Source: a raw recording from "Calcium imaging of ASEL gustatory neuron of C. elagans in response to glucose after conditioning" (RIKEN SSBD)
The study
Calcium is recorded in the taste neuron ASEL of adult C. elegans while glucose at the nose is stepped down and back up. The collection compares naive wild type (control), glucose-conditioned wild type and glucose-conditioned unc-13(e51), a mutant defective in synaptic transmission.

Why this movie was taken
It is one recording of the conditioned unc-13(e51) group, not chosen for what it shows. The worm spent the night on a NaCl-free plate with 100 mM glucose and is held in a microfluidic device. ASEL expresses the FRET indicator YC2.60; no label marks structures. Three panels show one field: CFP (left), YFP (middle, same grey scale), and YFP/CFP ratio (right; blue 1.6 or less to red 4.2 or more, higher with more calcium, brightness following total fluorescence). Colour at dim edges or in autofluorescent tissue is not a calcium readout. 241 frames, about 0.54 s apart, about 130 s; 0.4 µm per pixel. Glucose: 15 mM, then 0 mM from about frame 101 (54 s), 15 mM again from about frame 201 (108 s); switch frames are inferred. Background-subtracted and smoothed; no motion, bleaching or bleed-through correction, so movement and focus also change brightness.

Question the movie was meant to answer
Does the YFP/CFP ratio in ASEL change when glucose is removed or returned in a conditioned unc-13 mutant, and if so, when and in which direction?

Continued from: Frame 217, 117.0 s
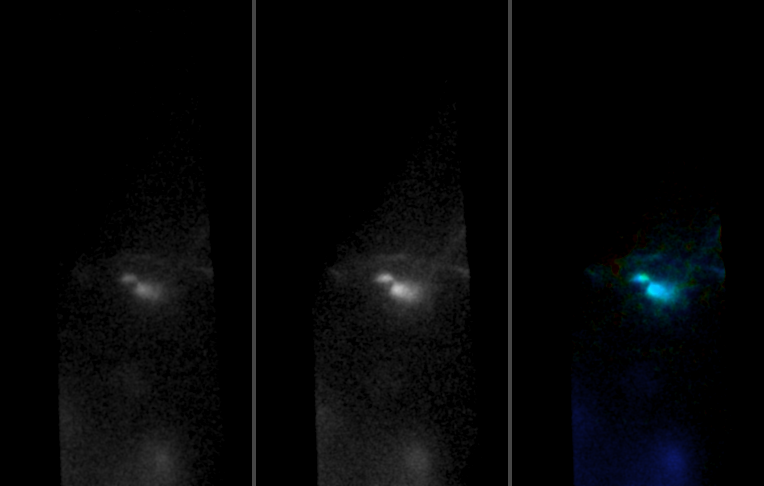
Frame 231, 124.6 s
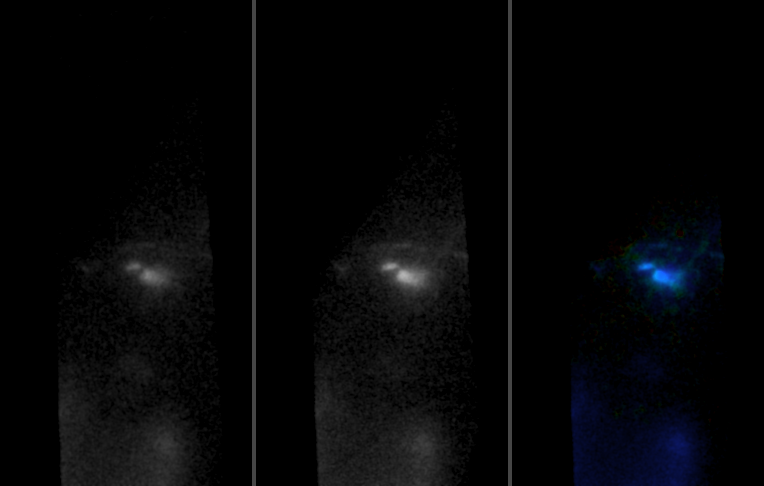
ASEL's calcium keeps falling after glucose returns, but more slowly, and ends slightly below its level before removal. The probable soma slips from about 2.2 at 117.0 s to roughly 2.0 by 120.8-121.9 s and 1.8-1.9 by 124.6 s, without the rebound that followed the dip at 85 s. This persistence, about 16 s after the inferred switch, makes suppression by glucose more convincing, although this is still one worm and one return step.

The slowing fits pumps and exchangers clearing the last excess calcium after entry has declined. The final undershoot could mean that glucose hyperpolarizes ASEL or closes channels that leak at rest, but YFP bleaching over two minutes could also lower the ratio this much. Most of the fall precedes the head shift at 124.6 s, so movement matters mainly for the last step.

The smaller body falls in parallel, staying marginally higher, which still fits either one cell or a coupled neighbour.

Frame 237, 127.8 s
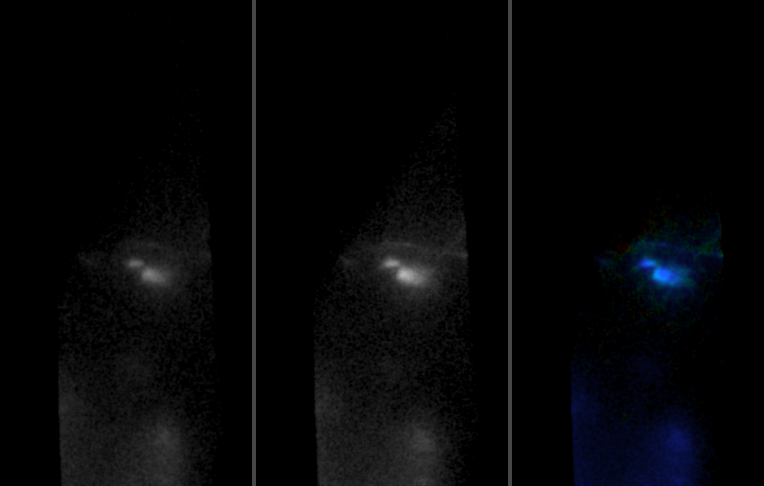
ASEL's calcium stays low through the end of this interval, about 20 s after glucose returned. The probable soma holds near 1.8-1.9, perhaps ending close to 1.8, a drift no larger than its usual wobble, while the head moves only slightly. Calcium leak and clearance are therefore probably near balance again. No new rise like those in zero glucose appears, which supports continued suppression by glucose. The slight undershoot persists, but bleaching remains an alternative to hyperpolarization, and the ratio is nearing the scale's floor, so little further fall could be read.

The smaller body slips from marginally above the soma to about level or slightly below it, too small a change to separate one cell from a coupled neighbour.

Overall, this conditioned unc-13 worm shows high, fluctuating calcium without glucose and low calcium with it. That fits a glucose-off response not needing normal fast synaptic input, though the early onset and single cycle leave spontaneous activity possible.

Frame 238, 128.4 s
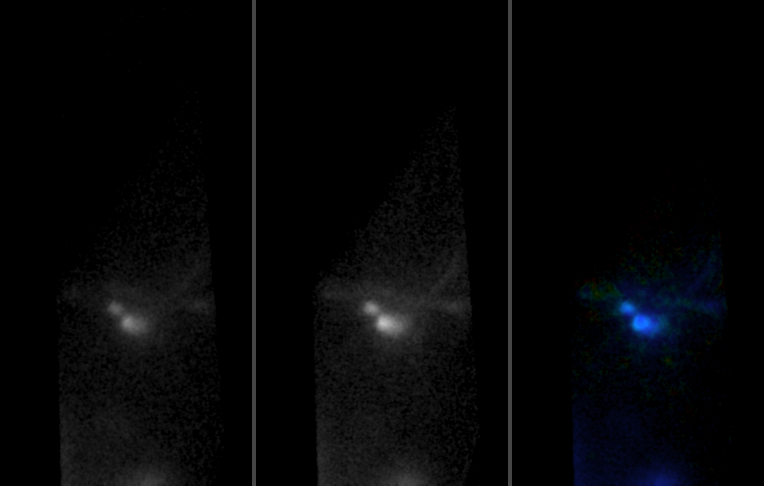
ASEL's calcium stays low as the worm's head suddenly moves, about 20 s after glucose returned. The probable soma and its smaller neighbour shift together by about 21 µm, roughly two and a half soma lengths, in half a second, and the autofluorescent tissue behind them moves the same way, so the whole head is displaced. Residual muscle contraction in this unc-13 worm or fluid flow in the device could do this.

The soma's ratio remains near 1.8-1.9 although both bodies become rounder and the arching process gives way to diverging strands, suggesting some tilt or depth change. Such a large shift therefore produces no false calcium change here, making movement a still weaker explanation for the much larger rises and falls seen with less displacement. The smaller body edges up to about the soma's level, within wobble. One frame after the movement is too soon to exclude a delayed calcium response.

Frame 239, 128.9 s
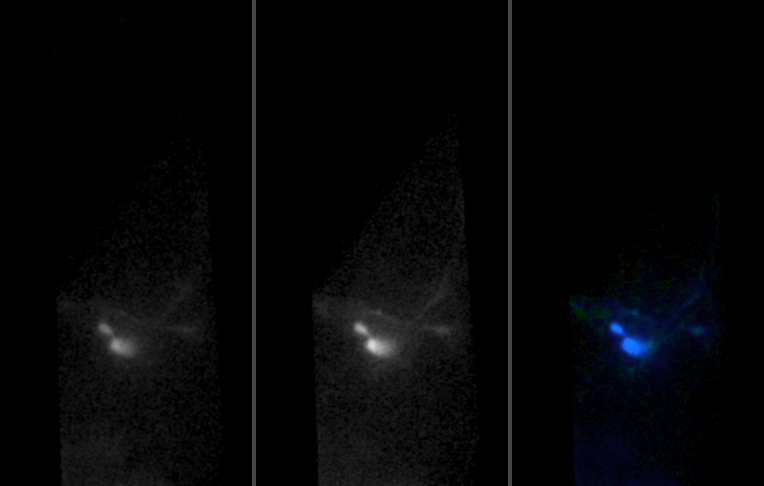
ASEL's calcium remains low while the head moves again, by about one soma width in half a second, with glucose back for about 20 s. The probable soma's ratio stays near 1.8-1.9, so calcium leak and clearance still appear balanced. The second frame after the sudden displacement shows no delayed rise, although a response slower than about a second remains possible.

The soma and its smaller neighbour travel together and become sharper and brighter in both CFP and YFP, and the arching process reappears alongside the diverging strands. The tissue has therefore probably tilted or moved back toward focus, through residual muscle contraction or fluid flow. Because refocusing brightens both channels without raising the ratio, it cannot easily explain the earlier large swings, in which CFP dimmed while YFP stayed bright.

The smaller body matches the soma's ratio, and a narrow bridge still joins them, but neither separates one cell from touching neighbours.

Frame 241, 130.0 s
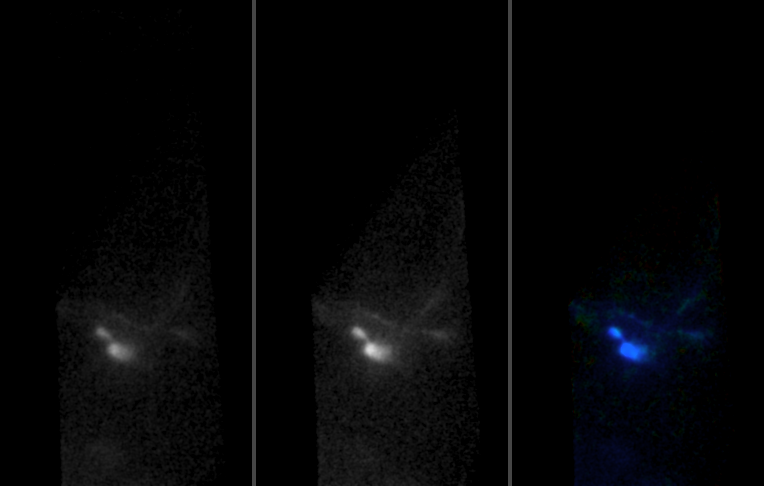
ASEL's calcium stays low as the recording ends, about 22 s after glucose returned. The probable soma remains near 1.8-1.9 and the smaller body stays about level with it, so calcium leak and clearance still appear balanced. The head makes one small further shift, roughly a fifth of a soma width, mostly in the first half second, then nearly stops. About 2 s after the large displacement began, no delayed rise has appeared, so movement does not visibly drive calcium entry here. The slightly higher ratio on the diverging strands comes and goes in dim signal and is not evidence of neurite calcium.

The worm therefore ends in the low state that followed glucose return, without the rebounds seen in zero glucose. This fits glucose suppressing ASEL without needing normal fast synaptic input, whether by a direct action on ASEL or through neuropeptides or gap junctions. One cycle cannot exclude coincidence with spontaneous activity, and without the control recordings this movie cannot show what conditioning or unc-13 contributes.

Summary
ASEL is a taste neuron in which sensory depolarization is known to admit calcium through voltage-gated channels (PMC6401061); pumps and exchangers then clear it. In 15 mM glucose, the probable ASEL soma drifted from a YFP/CFP ratio of about 2.4-2.5 to 2.0-2.1 by 40 s, apart from a 4 s rise to 2.7 near 27 s. Around glucose removal, calcium crept up from about 52 s, climbed most steeply at 54-56 s, and was near the top of the scale by 58-60 s. It did not stay flat: it dipped to 3.5 at 63-64 s, recovered by 67 s, fell from 70 s, swung between about 2.6 and 3.1 from 74 to 81 s, reached 2.3 at 84-86 s, then returned to roughly 3.5 by 89-90 s. After glucose returned at about 108 s, the ratio fell to about 2.1 by 117 s and 1.8-1.9 by 124.6 s, and stayed there to the end. Entry probably outpaced clearance intermittently without glucose and eased when it returned. Abrupt head movements near 36 and 128 s, of up to 16-21 µm in half a second, did not produce comparable changes.

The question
Yes, the ratio changes at both steps: it rises around glucose removal and falls after glucose returns. The rise is in the 52-60 s frames (58.5 s against 36.8 s), and the fall in the 108-124.6 s frames, with the low level held to 130.0 s. From 51.5 to 60.7 s CFP fell by almost half while YFP hardly changed, and from 108 to 117 s CFP rose by about half while YFP dimmed only slightly, which supports FRET over focus. A slow foot began about 2 s before the inferred switch, but the steep rise came within one frame of that in two other conditioned unc-13 worms and a naive wild-type worm, which supports glucose as the trigger. Against this, large falls and rises occurred with no solution change. One cycle in one worm cannot isolate the effect of conditioning or unc-13; since the naive wild-type worm also rises at removal and ends low after return, neither appears to be required for these directions.

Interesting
First, ASEL's calcium repeatedly fell and recovered in constant zero glucose, notably around 63, 78, 85 and 95 s. Glucose absence may make ASEL excitable rather than simply hold it on. I am fairly sure of these swings, but not of the cause: another conditioned unc-13 worm swings between about 2.2 and 4.0 with glucose still present, so fluctuation is not confined to zero glucose. Longer recordings in constant glucose and without it, with voltage-gated calcium channel mutants and unc-13; unc-31 doubles to reduce neuropeptide release, would test channel cycling against peptide input.

Second, the smaller adjoining body showed the same large swings, delayed by 0.6-1 s at the first rise but not consistently afterwards. Several other ASEL recordings show a similar bead or lobe on a thin neck of the labelled neuron, so it is probably a swollen part of ASEL; a coupled neighbour is not excluded. Confocal stacks with a second ASEL marker would settle its identity.

Third, ASEL ended at 1.8-1.9, slightly below its 2.0-2.1 level before removal. Glucose may hyperpolarize ASEL or close resting channels, but confidence is low because bleaching could do this, and the size of the undershoot differs between worms: one conditioned unc-13 worm ends far below its earlier level and another ends almost level with it. Constant-glucose recordings under the same illumination, repeated steps and voltage recording would separate these.

